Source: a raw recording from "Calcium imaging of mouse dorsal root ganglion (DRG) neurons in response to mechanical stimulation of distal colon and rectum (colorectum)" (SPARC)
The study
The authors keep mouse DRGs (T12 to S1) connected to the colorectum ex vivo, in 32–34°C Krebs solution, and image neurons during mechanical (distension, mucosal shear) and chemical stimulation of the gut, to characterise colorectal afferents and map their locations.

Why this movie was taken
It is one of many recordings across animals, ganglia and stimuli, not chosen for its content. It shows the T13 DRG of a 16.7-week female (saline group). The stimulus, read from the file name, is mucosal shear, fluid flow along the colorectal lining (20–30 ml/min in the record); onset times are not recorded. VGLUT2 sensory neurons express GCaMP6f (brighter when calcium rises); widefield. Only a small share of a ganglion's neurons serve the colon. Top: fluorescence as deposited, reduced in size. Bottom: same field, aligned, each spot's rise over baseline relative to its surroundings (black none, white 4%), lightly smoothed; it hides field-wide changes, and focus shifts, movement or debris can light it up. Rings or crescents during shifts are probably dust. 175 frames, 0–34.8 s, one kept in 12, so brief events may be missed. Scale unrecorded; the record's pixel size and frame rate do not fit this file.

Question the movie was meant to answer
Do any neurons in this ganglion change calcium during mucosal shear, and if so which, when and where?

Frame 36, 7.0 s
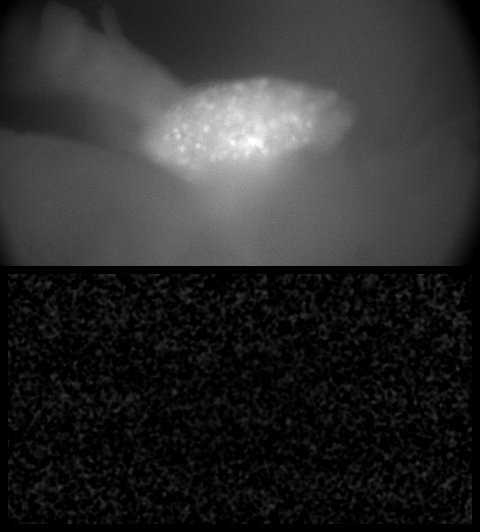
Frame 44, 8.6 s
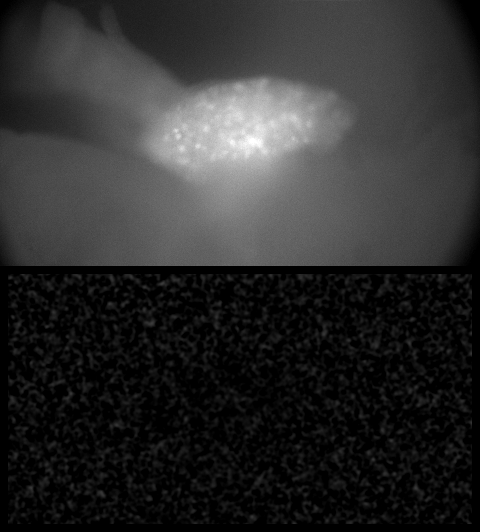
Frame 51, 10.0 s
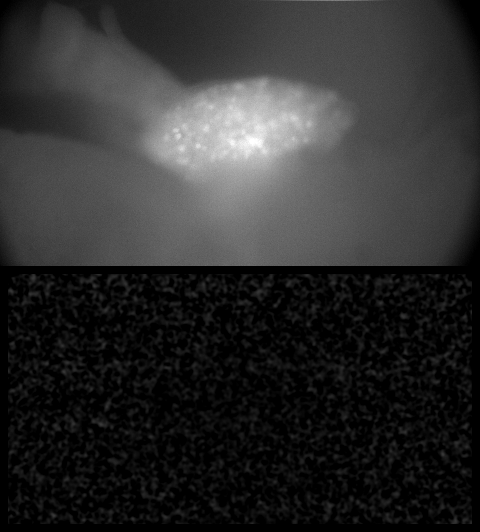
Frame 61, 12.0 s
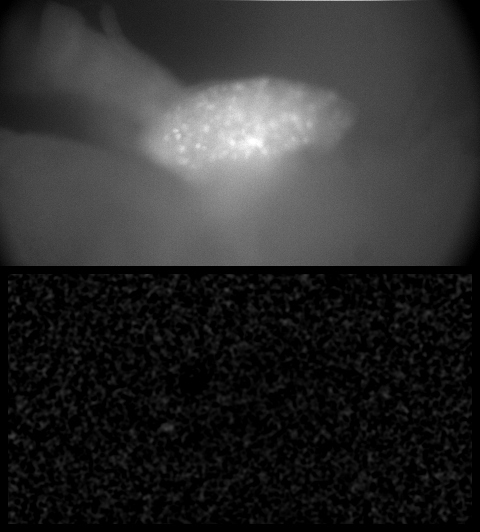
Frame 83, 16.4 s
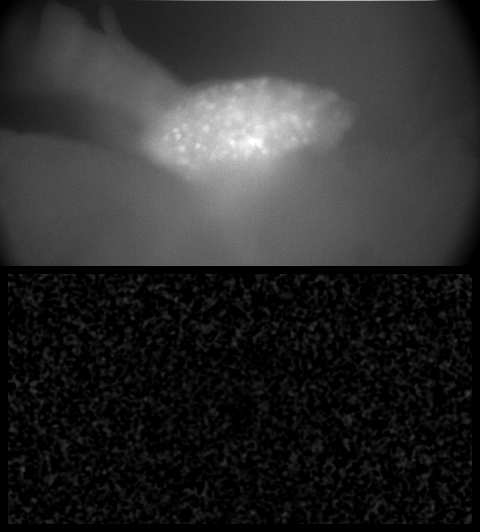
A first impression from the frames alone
One compact, unrepeated calcium-like rise, the only candidate response. Seen in frames: the rise-over-baseline map is blank here at 10.8 s, shows a faint patch at 11.8 and 12.0 s, and a clearly brighter one at 12.8 s in the same place. It is the only spot in the contact sheets that stands well above the speckle. From the earlier notes: the fluorescence itself rises about 2.5% near 13.0 s, halves by 13.6 s and lingers near 1% to about 15.6 s, without measurable tissue movement. Established: GCaMP6f brightens within a fraction of a second of a spike and takes 1 to 2 s to recover in these somata. Inference: a climb lasting more than a second suggests a train of spikes whose calcium summed in one neuron or two adjacent ones. This would fit a rapidly adapting mucosal afferent answering a start or change of flow, or one spontaneous burst. With no shear onset, the frames cannot choose.

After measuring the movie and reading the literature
One small, unrepeated flash in a gut-sensing ganglion
In one recording labelled as fluid flow along the gut lining, a single spot on the edge of a sensory ganglion brightened by about 2.5% and faded within six seconds, probably one or two nerve cells firing a short burst, but a speck drifted past at the same time and nothing shows that the flow caused it.

First, what could not be tested: when the shear began, whether the signal depends on calcium, and what a mote passing the rim does without a neuron firing. The recording therefore supports one event, not a response.

The event is real in the pixels. The patch leaves the noise near frame 59, climbs to 2.75% at frame 66, is below 1% by frame 69, and keeps a low tail to about frame 87; noise is 0.27%. None of 516 other sites exceeded 0.41% under the filter that gave 1.48% at the patch. It is present in the reduced fluorescence panel, so the processed bottom panel did not create it. There is no projection; keeping one frame in 12 can hide spikes or clip the peak, but cannot create a rise spread over about 28 frames. Lateral tissue movement is unlikely: shifts are at most 0.04 px, and an added blob fits better than displaced tissue (R2 0.85 against 0.12). A 2-3% dip in fine contrast at frames 68-71 follows the peak and coincides with the shadow.

The serious rival is a dark mote that the first reader did not see. Its shadow crosses this part of the ganglion during frames 55-73. On recheck, the patch brightens as the mote approaches (rho -0.97, frames 55-66), which counts against a neuron. Then it fades while the mote comes closer still (rho +0.87, frames 66-73), and 0.43-0.82% remains at frames 78-87, when the shadow is gone within error. The patch never travels with the mote. I keep a calcium event at about 70% and the mote at about 20%.

If it is neuronal, the size (12.7 x 6.4 px against 4-6 px) suggests an out-of-focus soma or two neighbours. The slow climb resembles a focused cell in the same-layer distension movie. Single spikes here recover in 1-2 s and sum above 0.5 Hz, so summed spikes are a fair inference, not a measurement. The trace fails the authors' criterion of 3% in 200 ms (largest step 0.70%).

The site is silent in 3 of 3 other movies of the ganglion, and planted copies show that an event of this size would have been seen even blurred; a half-size, blurred one would not. Silence to distension in the same layer is compatible with a mucosal afferent; silence in the one other shear movie counts against a dependable shear response.

PMC7991386 already reports shear-evoked low-rate transients and T13 as a centre of colorectal neurons, and a brief burst to light mucosal contact is textbook. 'Rapidly adapting to flow onset' remains untested. This is an ordinary, single candidate worth a timed, refocused repeat.

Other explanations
1) Optical or contact side effect of the drifting mote, about 20% (raised on recheck). For: patch and shadow start within about 4 frames; during frames 55-66 the patch rises as the distance falls from 81 to 38 px (rho -0.97). Against: as the distance falls further, 38 to 25 px, the patch fades (rho +0.87); the patch does not travel while the shadow moves about 50 px; tail without shadow at 78-87. Two slow monotonic courses give high rho by themselves. No other mote crossing over a ganglion was found: the 20200609 candidate proved to be tissue motion. 2) Tissue shift or focus change, about 4%. Against: shifts <=0.04 px. For: fine contrast of the neighbouring cells dips 2-3% at frames 68-71 (SD 1.1%), when the shadow covers them, after the patch peak. 3) Second particle, about 5%. Against: sub-pixel stability in a moving bath. 4) Two cells rather than one: halves rise together within noise; undecided. 5) Noise <1%.

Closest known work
Nearest: PMC7991386 (opened) - same preparation, indicator, stimulus and ganglion level; shear-evoked low-rate transients are reported there. Differs: males, program-controlled stimuli, detected somata. Left as new: nothing beyond one unassigned event in one female ganglion. PMC6513768 (opened): L5-S1, single spikes usually >3%, 1-2 s recovery, summation above 0.5 Hz; Fig 3C caption, typical shear response. PMC6288476 (opened, review passages): mucosal afferents generally silent at rest, brief burst to light stroking, present in splanchnic and pelvic pathways; electrophysiology, so the same firing pattern but not imaging. PMC5106201 (opened, one passage): no spontaneous activity after saline in an in vivo GCaMP3 DRG test; different preparation.

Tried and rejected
Movement along the rim gradient. Caustic moving with the mote. Separate time courses of the two halves. Field-wide jumps as a stimulus clock: none in this movie; present in distension movie other4 at frames ~106-132. Shadow search over the whole field: threshold near its own noise, not used. Shifted copies of the site (+-6 px) in the three other movies: none above 0.37%. Event census: in this movie the patch is the strongest of the eight sites listed (z 9.8, next 6.4 at the last frame); the two other-layer movies give only candidates at z<=7 that are weak or at the last frame; unaligned L6 and 20200609 censuses are contaminated or not motion-corrected, so not used. The two cells active in the same-layer distension movie are quiet here (maxima 0.65 and 0.70%).

